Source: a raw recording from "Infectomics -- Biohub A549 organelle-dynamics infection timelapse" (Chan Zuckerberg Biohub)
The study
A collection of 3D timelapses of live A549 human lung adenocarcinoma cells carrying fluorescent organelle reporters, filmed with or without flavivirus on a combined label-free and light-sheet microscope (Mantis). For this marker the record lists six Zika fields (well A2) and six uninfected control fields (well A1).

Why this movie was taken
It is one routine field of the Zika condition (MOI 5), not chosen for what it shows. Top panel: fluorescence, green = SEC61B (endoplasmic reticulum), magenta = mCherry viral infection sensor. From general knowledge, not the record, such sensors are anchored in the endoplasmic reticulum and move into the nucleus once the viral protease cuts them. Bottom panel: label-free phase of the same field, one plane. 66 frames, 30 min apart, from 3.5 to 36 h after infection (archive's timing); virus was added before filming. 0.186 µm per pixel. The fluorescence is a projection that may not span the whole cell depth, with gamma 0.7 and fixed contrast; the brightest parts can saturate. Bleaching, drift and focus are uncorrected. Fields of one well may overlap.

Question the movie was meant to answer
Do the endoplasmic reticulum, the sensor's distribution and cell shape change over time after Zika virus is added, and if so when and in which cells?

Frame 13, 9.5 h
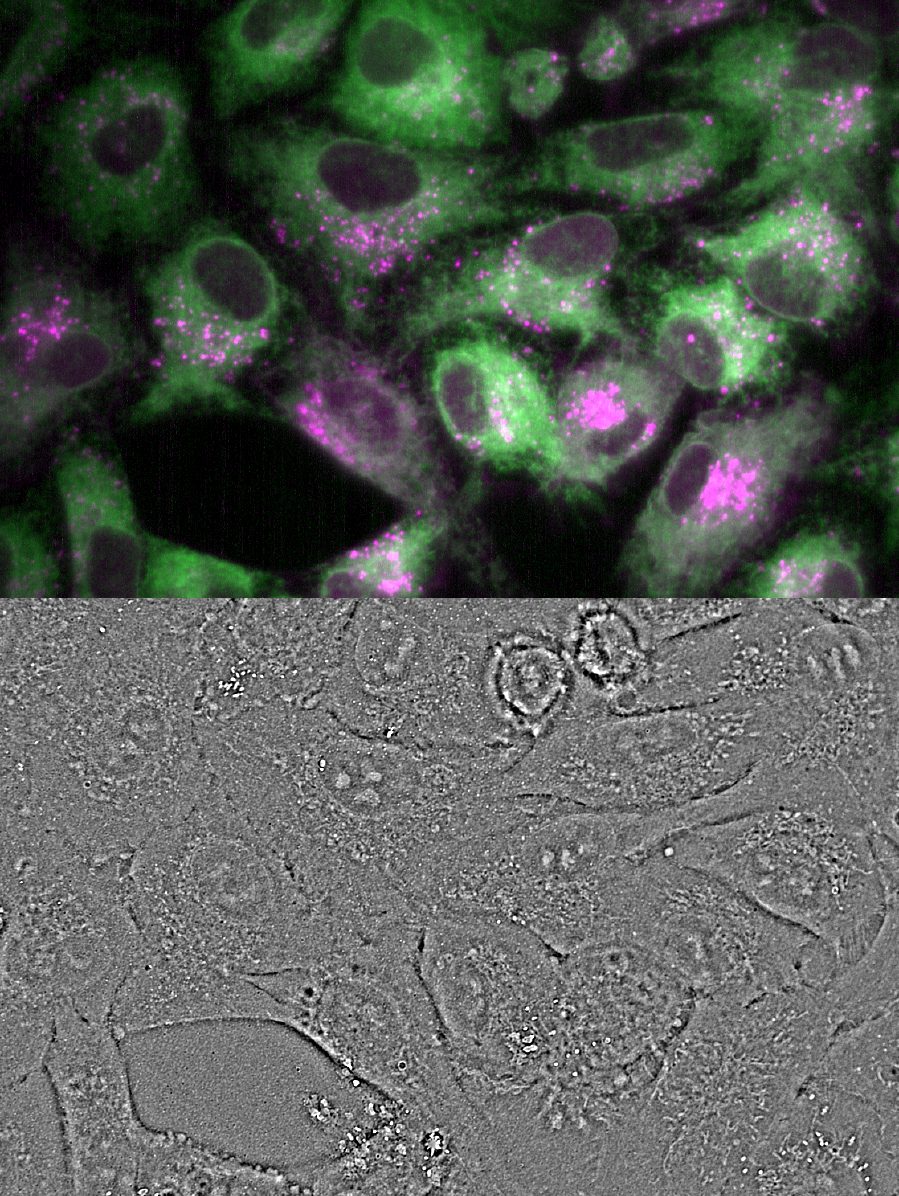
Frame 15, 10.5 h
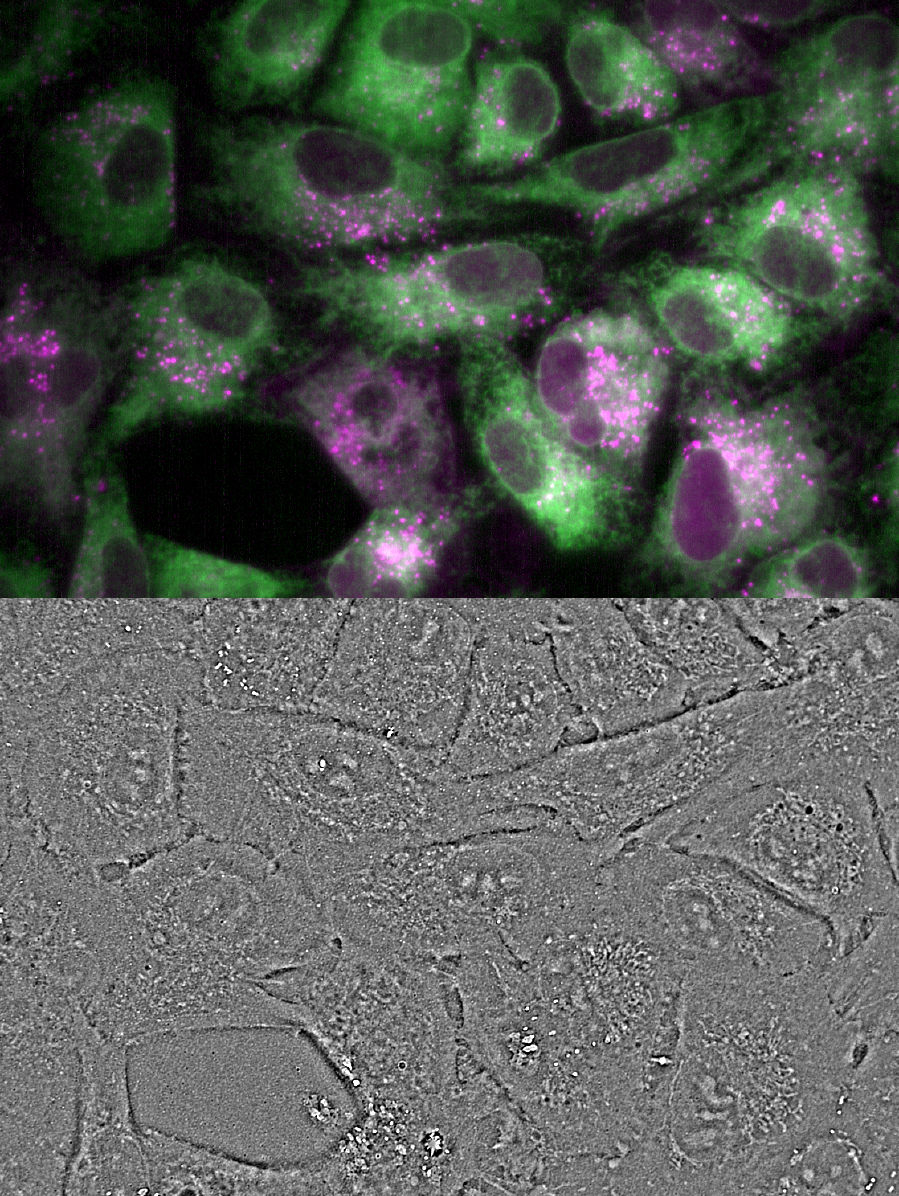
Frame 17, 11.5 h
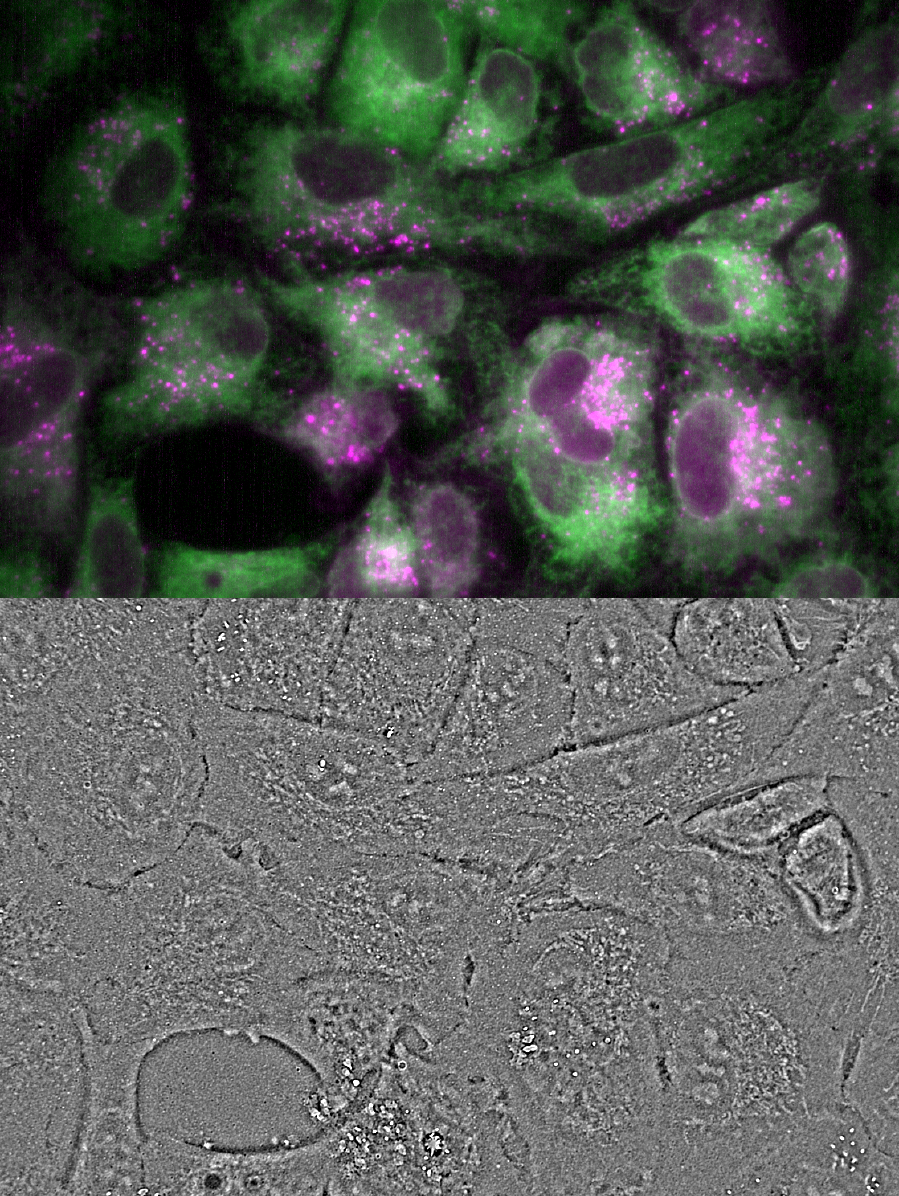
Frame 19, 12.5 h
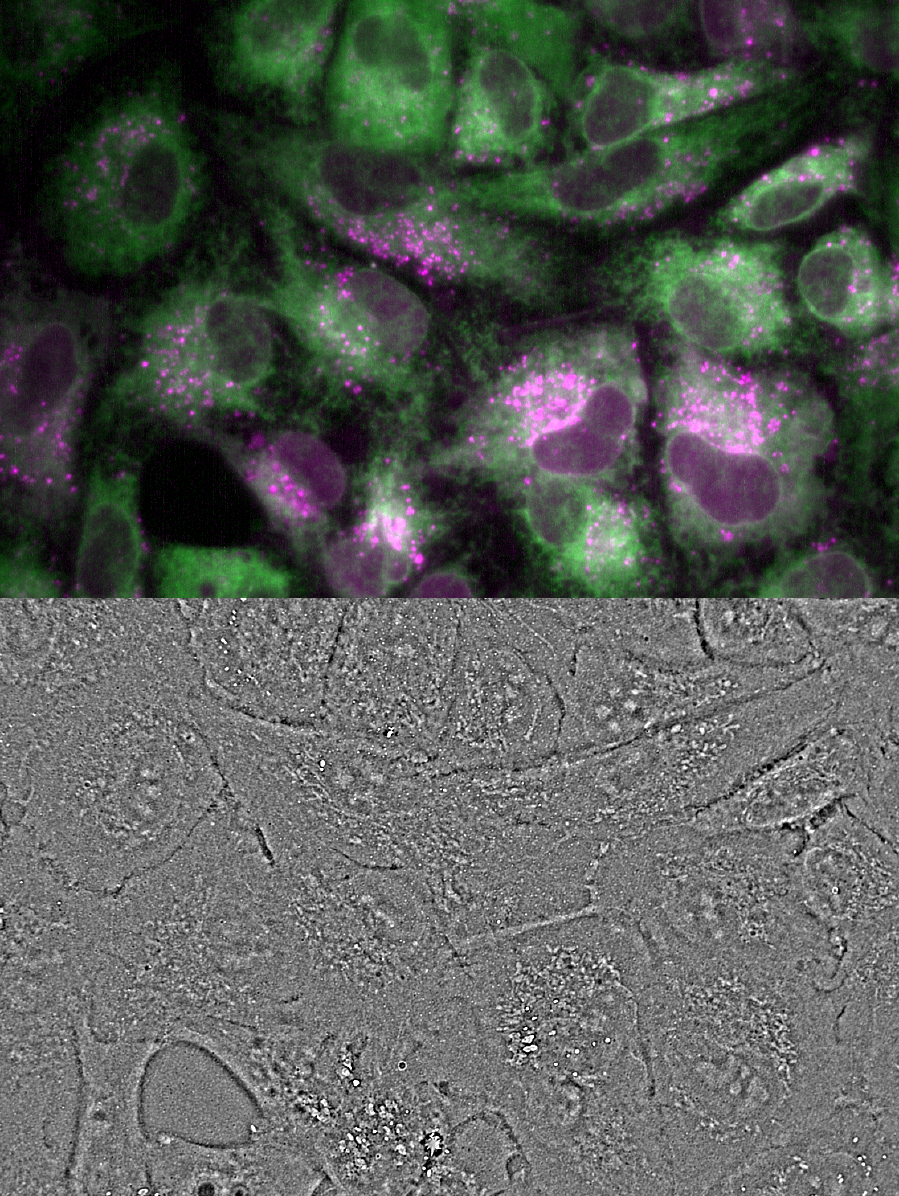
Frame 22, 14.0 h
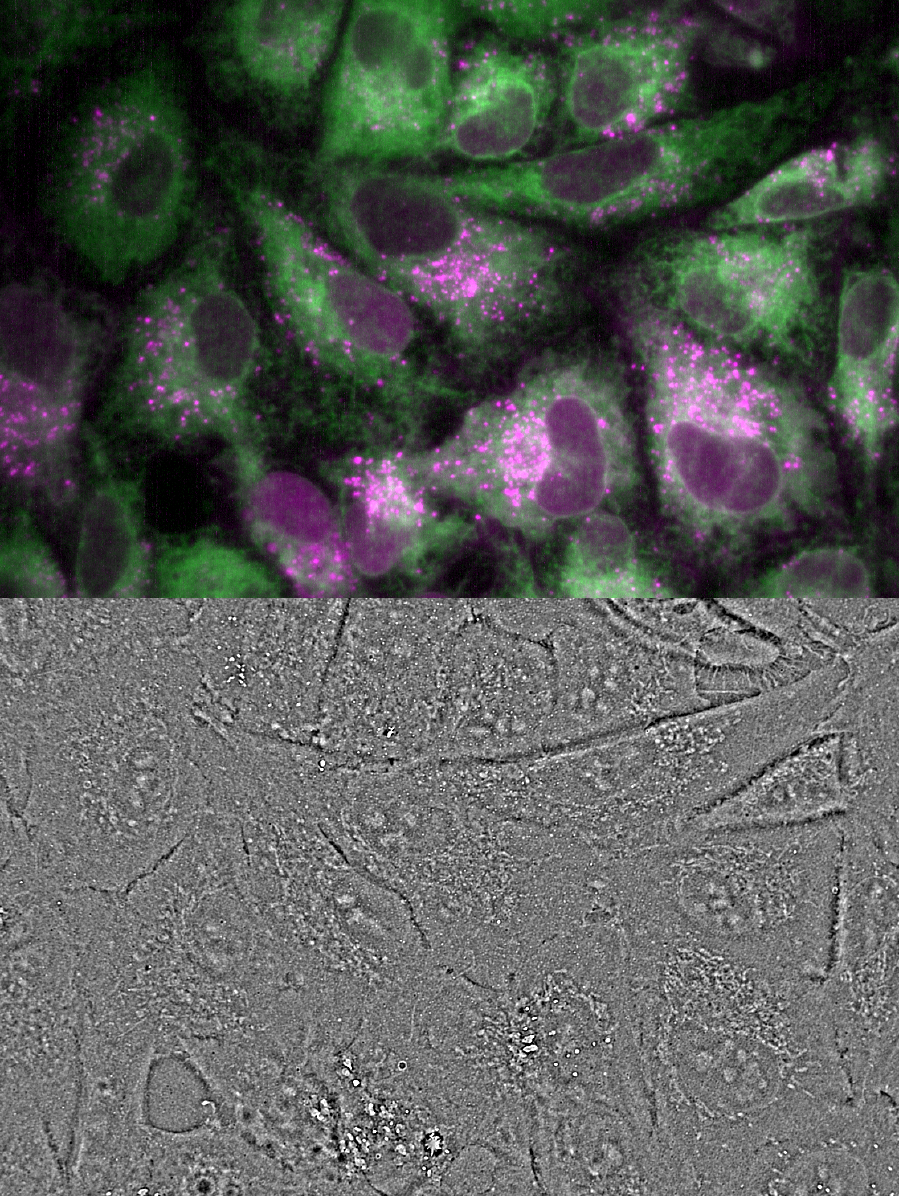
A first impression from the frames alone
The intense lower-border cell seen at 21 h may be the notched first daughter, giving a sister pair with opposite fates. The notes treat the intense cell that rises over the lower border at 21 h as one whose onset was missed. In the sheets the notched daughter can plausibly be followed: below the large spread cell's left daughter with a dim nucleus at 10.5-14 h, a very SEC61B-bright body at the lower border at 15.5-18 h, sensor-positive signal at 19-20 h, then an intense nucleus at 21 h. Its sister seems to drift to the right border with a dim nucleus, and may be the cell that rounds at 28.5 h and is two cells at 29 h. If so, one sister born at about 4 h converted while the other cycled again about 25 h later. Birth shortly after virus was added would then not fix the outcome, unlike the synchronised upper-edge sisters. The links across the borders are inference; another cell could have entered.

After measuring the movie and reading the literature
Claimed opposite-fate sisters: one link breaks at border
One daughter of an early division can be followed until she divides again at 28.5 h without the infection signal, but her sister left the picture still dim, just as what looks like a separate neighbouring cell came into view and later lit up, so the "opposite fates" story is not shown.

The key link of this claim could not be tested directly: the notched daughter leaves the picture at about 14.5 h, and none of four other fields of the well shows the area below the border. What can be seen at the border speaks against the link.

A cell dividing as filming began left two daughters at 4.0 h. The claim is that one was later caught by the virus, its sensor filling the nucleus, while the other divided. Half of this holds. The right-hand daughter drifts to the right border, stays at least partly visible, and carries a small red dot in the nucleus early and again later. She enters mitosis at 28.5 h and is two cells at 29.0 h, without nuclear sensor excess, and both her daughters stay dim to 36 h.

The notched daughter reaches the lower border with a dim, flat nucleus. In the coarse sheets her body then seems to brighten there. All frames show something else. From about 13.5 h a second ER-labelled body lies to her left while her own body is still in view. For three frames a valley at nearly the same place separates them, in 9 of 9 row bands, as deep as gaps between known cells and deeper than any of 28 profiles within one cell's ER. A phase edge runs beside it and at 14.5 h bends around her nucleus, leaving the bright body outside. It is this outside body whose nucleus becomes intense by 20.5-21 h.

I infer two cells, at about 80%. Several results do not help or go the other way: at 15 h the valley position is inconsistent; some earlier rows show dips as deep; ER brightness runs smoothly across the swap; and the sensor rise needed is no faster than in a comparator cell. A projection with one phase plane could make a folded cell look like two, or hide how they join.

The wider inference, that early birth does not fix outcome, gets no support. Of four other pairs followed, none looked discordant, but only one was born before 6 h, and it was followed only to 18 h. Nothing was tested about cause.

The record has no paper and no lineage analysis. Nuclear reporter conversion is known from a dengue reporter (PMC9640912); a Zika reporter is described in PMC5850402. Division of an unconverted cell in a mixed culture is ordinary. What remains is a corrected track, not a finding.

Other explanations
1. Same cell, its ER mass swinging to the left of the nucleus as it turned (about 18%). For: ER brightness rises smoothly, 176-187 at f21-22 to 225-248 at f24-26; R-G from -6 at f23 to 73 at f31 is like comparator C2's 41 to 117 in 4 h; the needed nuclear move, about 13 µm in 2 h, is ordinary. Against: valley and phase boundary at f21-23.
2. The intense cell is the reporter-rich daughter, born at about 11 h, that left at x about 440 px at f20-21, re-entering (a few per cent, within the two-cell reading). Against: its ER was dim.
3. The right-border dividing cell has another parent (about 5%). The neighbour's right-hand daughter also reached that border by f30. Against: the sister remains visible, with a nuclear dot early and again later.
4. Conversion is bleed-through or bleaching. Rejected: by f35-40 R-G is 156-191 with green at 34-43. At f28-30 green overlaps the nucleus (113-153), so onset time is approximate.
5. Projection artefact: the movie shows a projection, gamma 0.7, with saturation, and one phase plane. Overlap in depth could merge two cells or make a fold look like two; it can hide the true boundary but would not by itself make a phase edge at the same place. Only the raw 3D stack and the field below could settle this.

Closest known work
Nearest, PMC9640912 (opened, passages): dual ER and dengue-protease reporter in live U2OS cells; nuclear reporter rises roughly linearly in infected cells and not in mock. Same: cleavage reporter moving to the nucleus, per-cell timing, normalised to ER signal in the nucleus. Differs: dengue, not Zika; the passages read show no sister analysis. Nothing is left as new beyond it, because the discordant pair is not shown.
PMC5850402 (opened, passages): Zika NLS-GFP reporter cells in real time; says it could be used to study mitosis. Differs: the passages read contain no sister-fate data.
PMC5180086 (abstract only): Zika reduces proliferation and disturbs mitosis in neural progenitors. Differs: cell type, no sister fates.
PMC9708068 (abstract only): sister cells in organoids share proliferation fate. Differs: no virus.
No paper on sister-cell concordance of flavivirus infection was found; weak evidence of absence.

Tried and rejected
Overlap with 002001, 000001, 002000 and 000000 by template matching: fluorescence gave scattered, inconsistent offsets; phase, run for the first three only, matched at zero shift, which is fixed optical dirt. No true-overlap pair was available as a positive control.

Sensor kinetics as an identity test: not decisive. ER brightness continuity: favours one cell, weakly. Valley test at f24-26: not usable, position varies.

Other sister pairs: the main upper-edge pair (born about 9.5 h) both convert; the main large-cell pair both stay intermediate; in 002001 a pair born at about f20 both stay unconverted to f66 (sampled); in 000001 a pair born at f5-6 both look dim to f30. No clear early-born discordant pair in 000000 (sampled). So 0 of 4 pairs followed look discordant, only one of them born before 6 h.

A maximum red-excess measure near the right border after f51 was contaminated by a neighbouring intense cell and puncta; the frames in a check were used instead.

Control 002000: area with strong red excess at or below 0.81%, against peaks of 2.7-5.5% in the Zika fields. Crude: it counts cytoplasmic reporter too.

